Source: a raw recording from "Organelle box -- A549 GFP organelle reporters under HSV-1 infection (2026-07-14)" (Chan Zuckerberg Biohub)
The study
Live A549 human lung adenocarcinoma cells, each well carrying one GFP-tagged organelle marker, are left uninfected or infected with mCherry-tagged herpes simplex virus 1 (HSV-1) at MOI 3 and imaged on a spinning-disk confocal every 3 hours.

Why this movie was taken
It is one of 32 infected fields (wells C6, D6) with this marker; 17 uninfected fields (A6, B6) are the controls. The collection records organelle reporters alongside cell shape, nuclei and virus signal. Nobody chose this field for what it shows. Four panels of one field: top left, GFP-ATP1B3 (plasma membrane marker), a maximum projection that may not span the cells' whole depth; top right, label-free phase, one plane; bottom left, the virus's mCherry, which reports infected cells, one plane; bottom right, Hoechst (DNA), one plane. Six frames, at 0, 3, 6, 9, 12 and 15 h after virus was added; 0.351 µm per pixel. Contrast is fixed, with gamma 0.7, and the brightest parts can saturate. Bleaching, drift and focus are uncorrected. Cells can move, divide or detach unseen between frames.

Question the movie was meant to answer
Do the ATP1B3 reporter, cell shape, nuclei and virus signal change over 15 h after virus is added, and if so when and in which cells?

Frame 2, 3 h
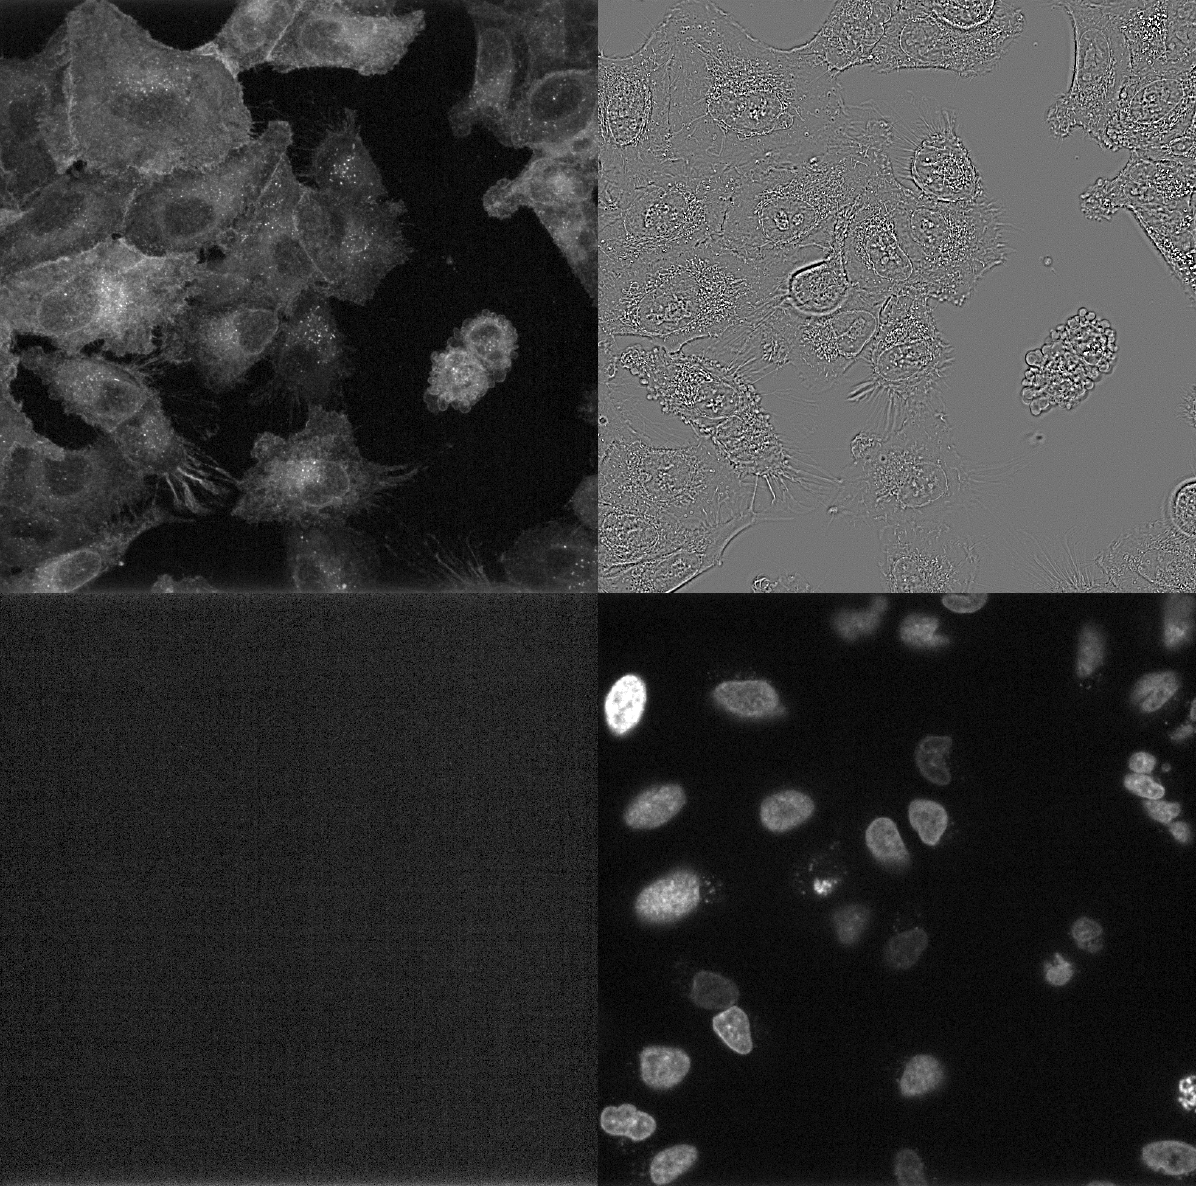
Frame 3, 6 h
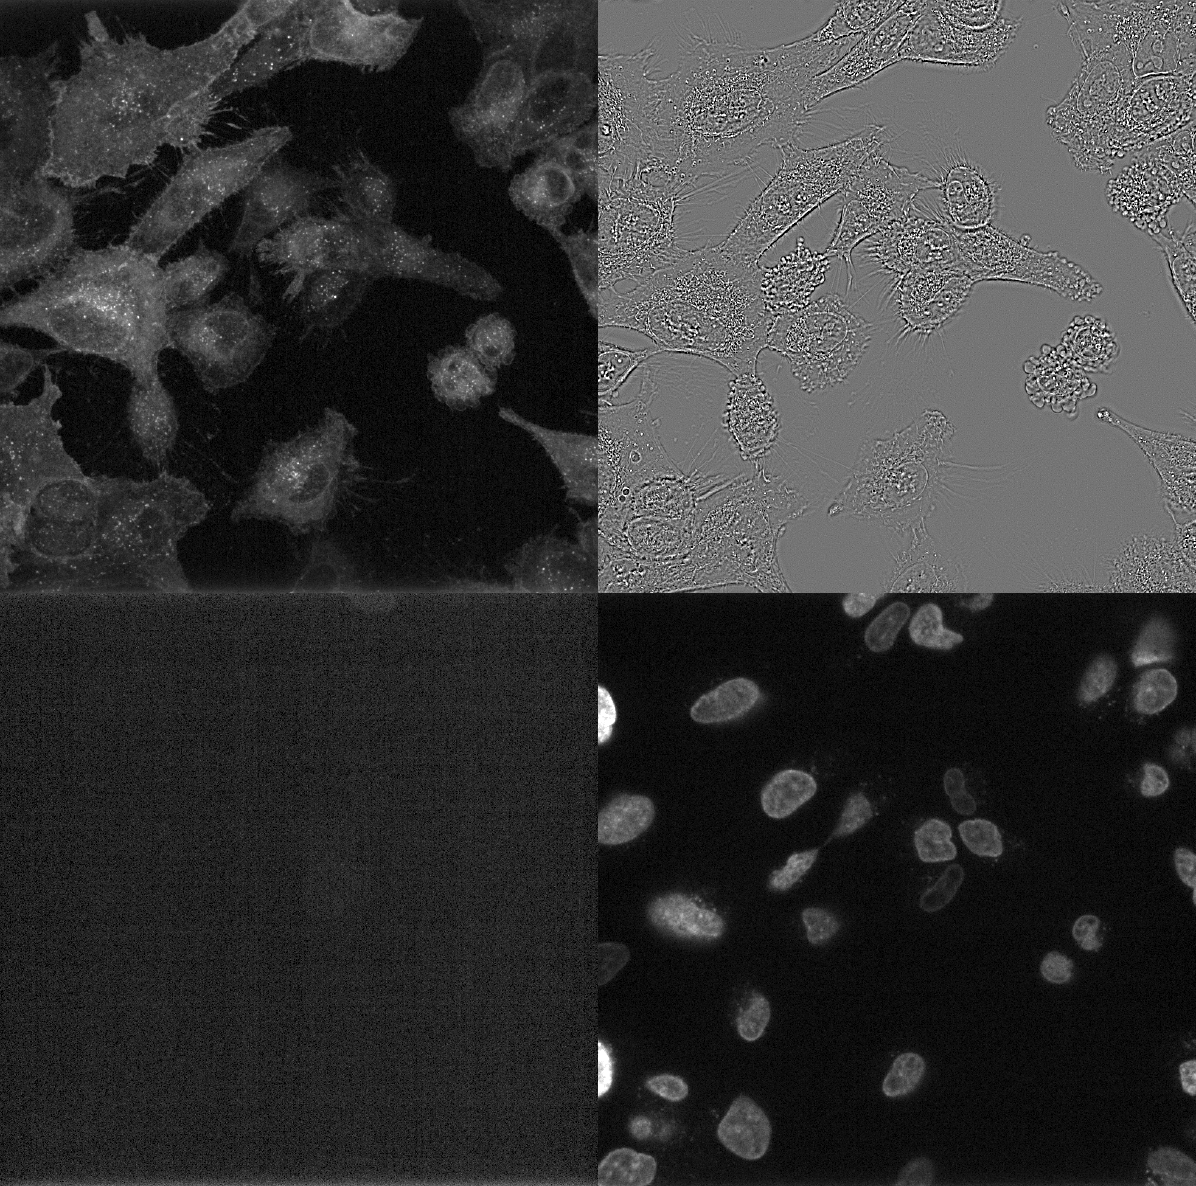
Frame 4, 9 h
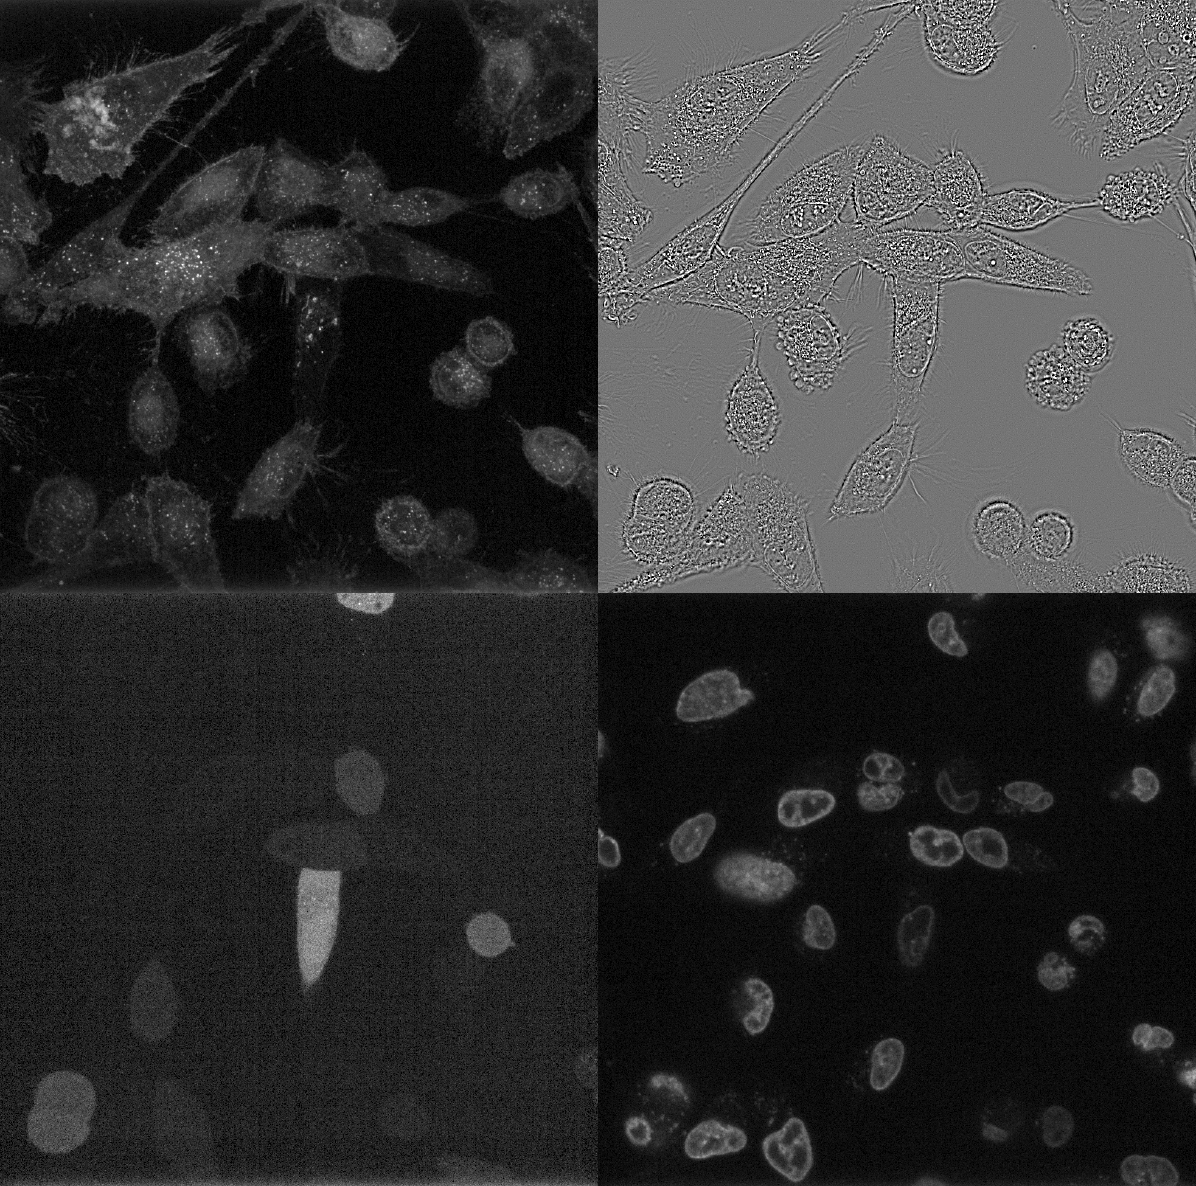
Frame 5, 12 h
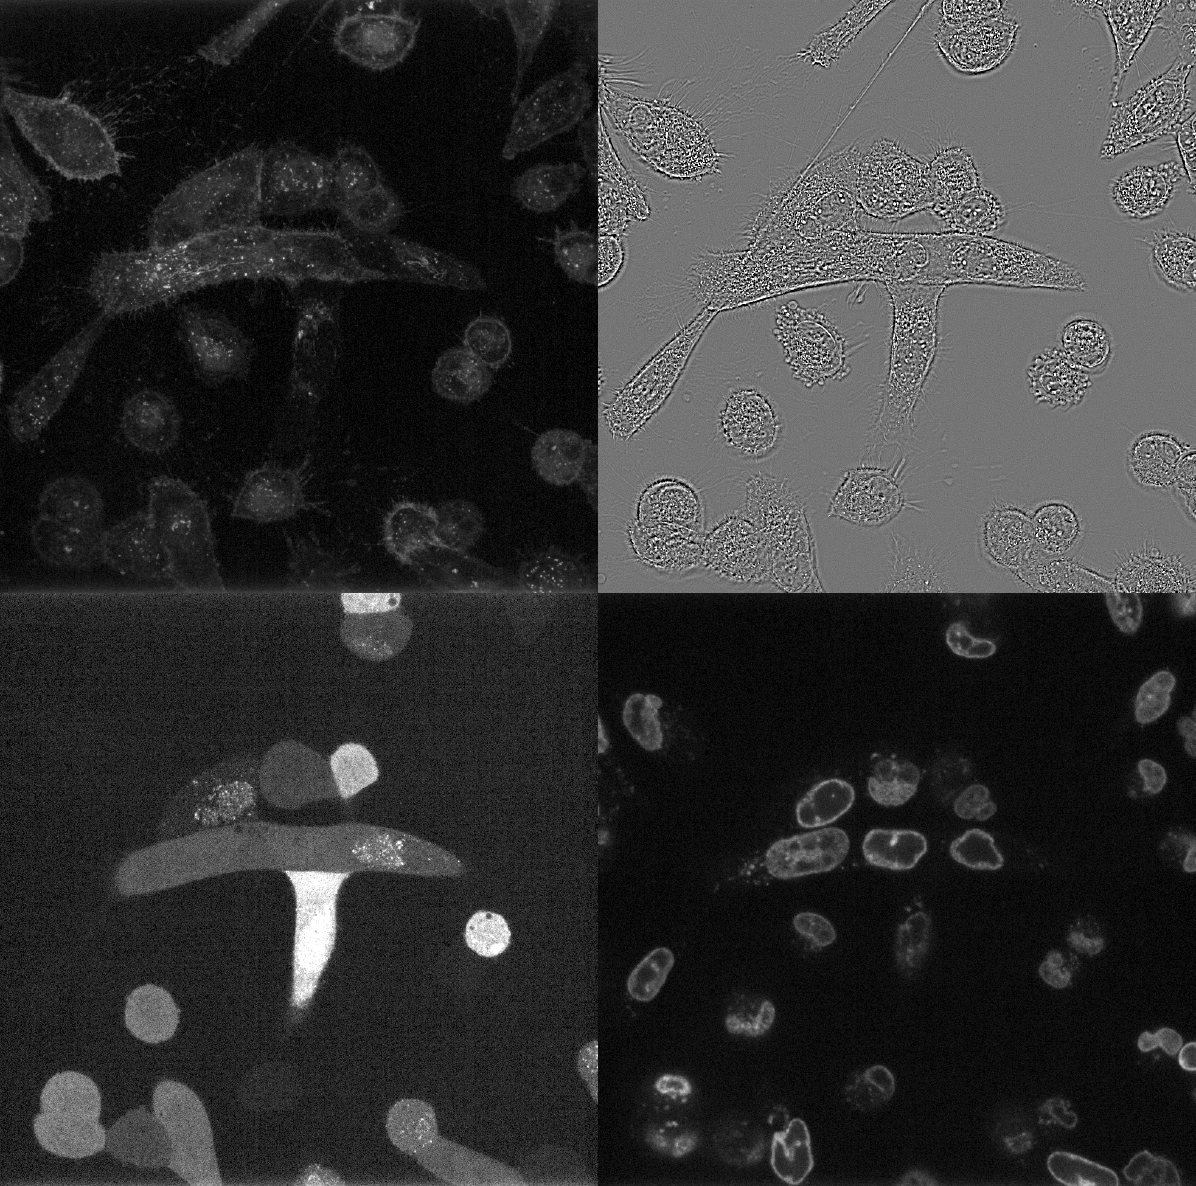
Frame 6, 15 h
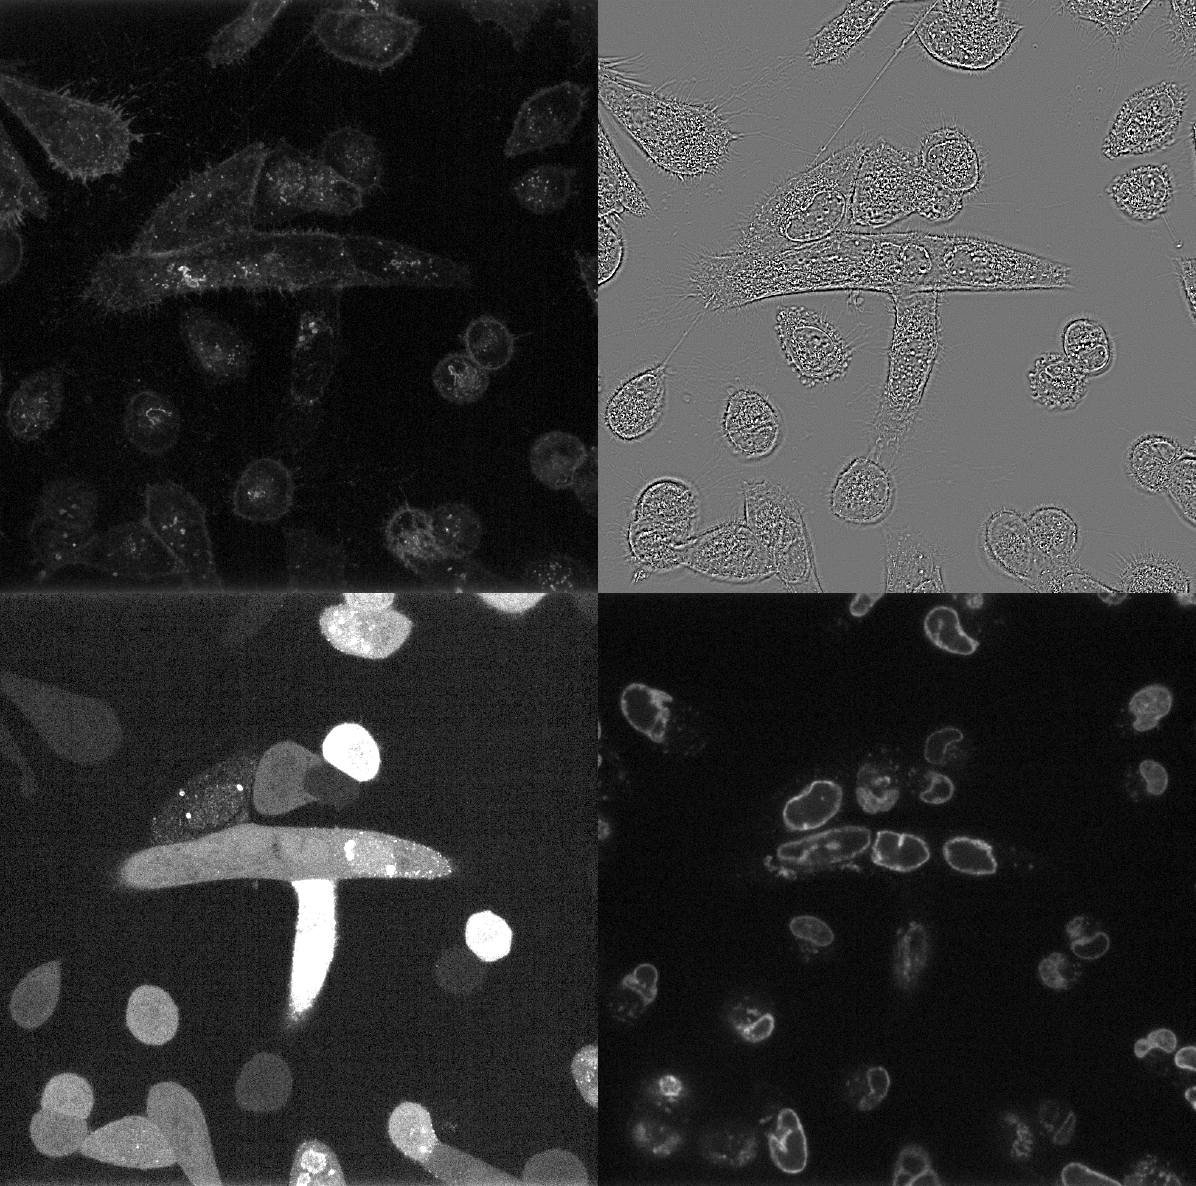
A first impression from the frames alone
Nuclear mCherry puncta do not follow mCherry amount: a faint cell has them, while a far brighter cell was diffuse at 9 h. Frames: the upper neighbour has a hollow nucleus at 9 h with no clear mCherry, then at 12 h shows nuclear puncta with very little diffuse signal. The abutting cell is already bright at 9 h, when it is not saturated, and its signal is diffuse with no obvious nuclear foci. Inference: a simple concentration threshold for aggregation predicts the opposite order. Possible causes are a different stage of infection, a viral partner that recruits the tagged protein, or a mixed stock in which some genomes express a fused and others a free or cleaved mCherry. The background does not name the tag, so none can be chosen.

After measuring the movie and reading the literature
Brighter virus reporter does not mean nuclear dots
In one field of lung cells infected with a red-tagged herpes virus, a faint cell filled its nucleus with red dots while a brighter neighbour's nucleus stayed smooth, and about one in six comparably faint nuclei in four fields looked dotted, for a reason the movies cannot settle.

What cannot be tested comes first. The record does not name the tagged protein, and no staining, purified virus stock or z-stack is available, so the cause of the dots is open.

What is seen holds up. The upper neighbour of the fused band has no clear mCherry at 9 h. At 12 h grains fill its hollow nucleus (median 423, granularity three times expected noise) while its cytoplasm is barely above background. The cell abutting the band is at 981 at 9 h, unsaturated, and its nucleus is smooth. Pasting the neighbour's dots into it makes them visible at full and half strength but not at a quarter, so equal dots in that plane are excluded and weaker ones are not. Later frames of this cell are saturated. A closer match lies within the 12-h frame: two band nuclei at 413 and 472 are smooth beside the punctate 423. Amount alone does not decide.

Dots recur clearly in two of three other infected fields; the third has 1 of 40 nucleus-frames. One uninfected movie has none. Over four infected fields, 18 of 77 nucleus-frames in the reliable brightness range pass the threshold, or 13 of 77 after setting aside five probably caused by adjoining bright cells. Above that range 6 of 75 pass, but most injected dots are missed there, so I make no claim of an inverse trend.

Two explanations remain close. A capsid-like fusion plus soluble mCherry, from a mixed or recombined stock or cleavage, would give the three patterns seen. Four of four nuclei punctate at 9 h and followed to 15 h stayed so. Against it, all four also gained diffuse signal, two smooth nuclei later became punctate, and the 12 nuclei that stayed smooth ended too bright for a reliable test. A single fusion virus at different stages is almost as likely: tagged VP26 aggregation changes with progression, and one fusion virus can show several patterns. I give 0.45 and 0.40.

The nearest print is a designed pseudorabies mixture with punctate VP26-mRFP nuclei and free reporter filling other cells. Recombination of reporters in HSV-1 is also documented. What is new is only this instance, including one syncytium with dots in one of three nuclei, where prior fusion order is unknown.

The mCherry panel is a single plane, so projection did not make the dots; downsizing, 8-bit coding and focus may have hidden weak ones. The practical message is a caution: in these fields mCherry brightness is not one uniform measure of infection.

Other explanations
1. One fusion virus, dots set by infection stage or a partner (about 0.40). For: tagged VP26 aggregation varies with tag, cell type and progression (PMC3432071); a single VP26-fusion virus can show nuclear, membrane and whole-cell signal (PMC5977239); two smooth nuclei became punctate. Against: hollow chromatin did not predict dots (6/21 hollow, 12/56 not, at 60-500), but this count contains the five suspect detections and the hollowness ratio is crude, so it is weak.
2. Free reporter aggregating above a concentration or entering lysosomes (about 0.08). Against: equal or fainter nuclei are punctate and brighter ones smooth; dots fill the nuclear outline. Some cytoplasmic dots could be lysosomal.
3. Single-plane focus hiding dots in bright cells (about 0.05 for the whole effect, larger for the across-field trend). The abutting nucleus is visible but dim in the Hoechst plane at 9 h, so dots above or below it cannot be excluded.
4. GFP bleed-through or hot pixels (below 0.02): texture correlation -0.10 to 0.06 unshifted in six nucleus-frames (up to 0.19 at the best 3-pixel shift), and dark controls.

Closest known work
Nearest: PMC3116869 (passages read). Pseudorabies VP26-mRFP gives punctate nuclei, a second virus's free dTomato fills cells, and dual-infected neurons show both viruses' reporters. Same: the two signal patterns and their combination. Differs: another virus, neurons, a deliberate mixture.
PMC3432071 (passages read): HSV-1 tagged VP26 nuclear aggregates vary with tag, position, cell type and progression. Differs: no per-cell amount-versus-dots comparison in the passages read.
PMC4664988 (passages read): variable incorporation of tagged VP26; recombination moved an NLS pattern into 12% of clones of a Brainbow HSV-1.
PMC5977239 (passages read): HSV-2 VP26-mNeonGreen, mixed patterns from one virus.
PMC12716837 (passages read): eYFP-VP26 marks nuclear capsids; cells progress at different rates.
PMC5138200 (passages read): NLS-mCherry HSV-1, number of genomes expressed per cell.
PMC6832731, PMC6570482: abstract openings only.
Left as new: only the example itself in this dataset, dots decoupled from mCherry amount in live A549 cells, and one syncytium with dots in one of three nuclei.

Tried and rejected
First nucleus script failed on saving, rerun as a check. Inverse trend of granularity with brightness (Spearman -0.51, -0.20, -0.23 at 9, 12, 15 h): not claimed, because sensitivity falls with brightness (injected dots found in 23/23, 30/31, 11/38, 4/29 by rising brightness; half strength 17/23, 1/31, 0/38, 0/29) and five detections are suspect. Hoechst hollowness: no relation with granularity at 12 and 15 h; negative at 9 h (rho -0.37, p 0.03). N/C ratio: overlapping. Field clustering (0/19 in field_D_6_12 vs 12/46 elsewhere at 15 h, p 0.013): chosen after looking; 4 of those 12 are among the suspect detections, so not claimed. None of these was recomputed without the five.
PROCESSING: mCherry is one plane, not a projection or average, but it is downsized, gamma-coded and stored as 8-bit video. That is unlikely to make dots confined to some infected nuclei, but it could blur weak dots; the injection was done after decoding and does not test this. Saturation removed bright cells. Three-hour gaps hide order and fusion times.

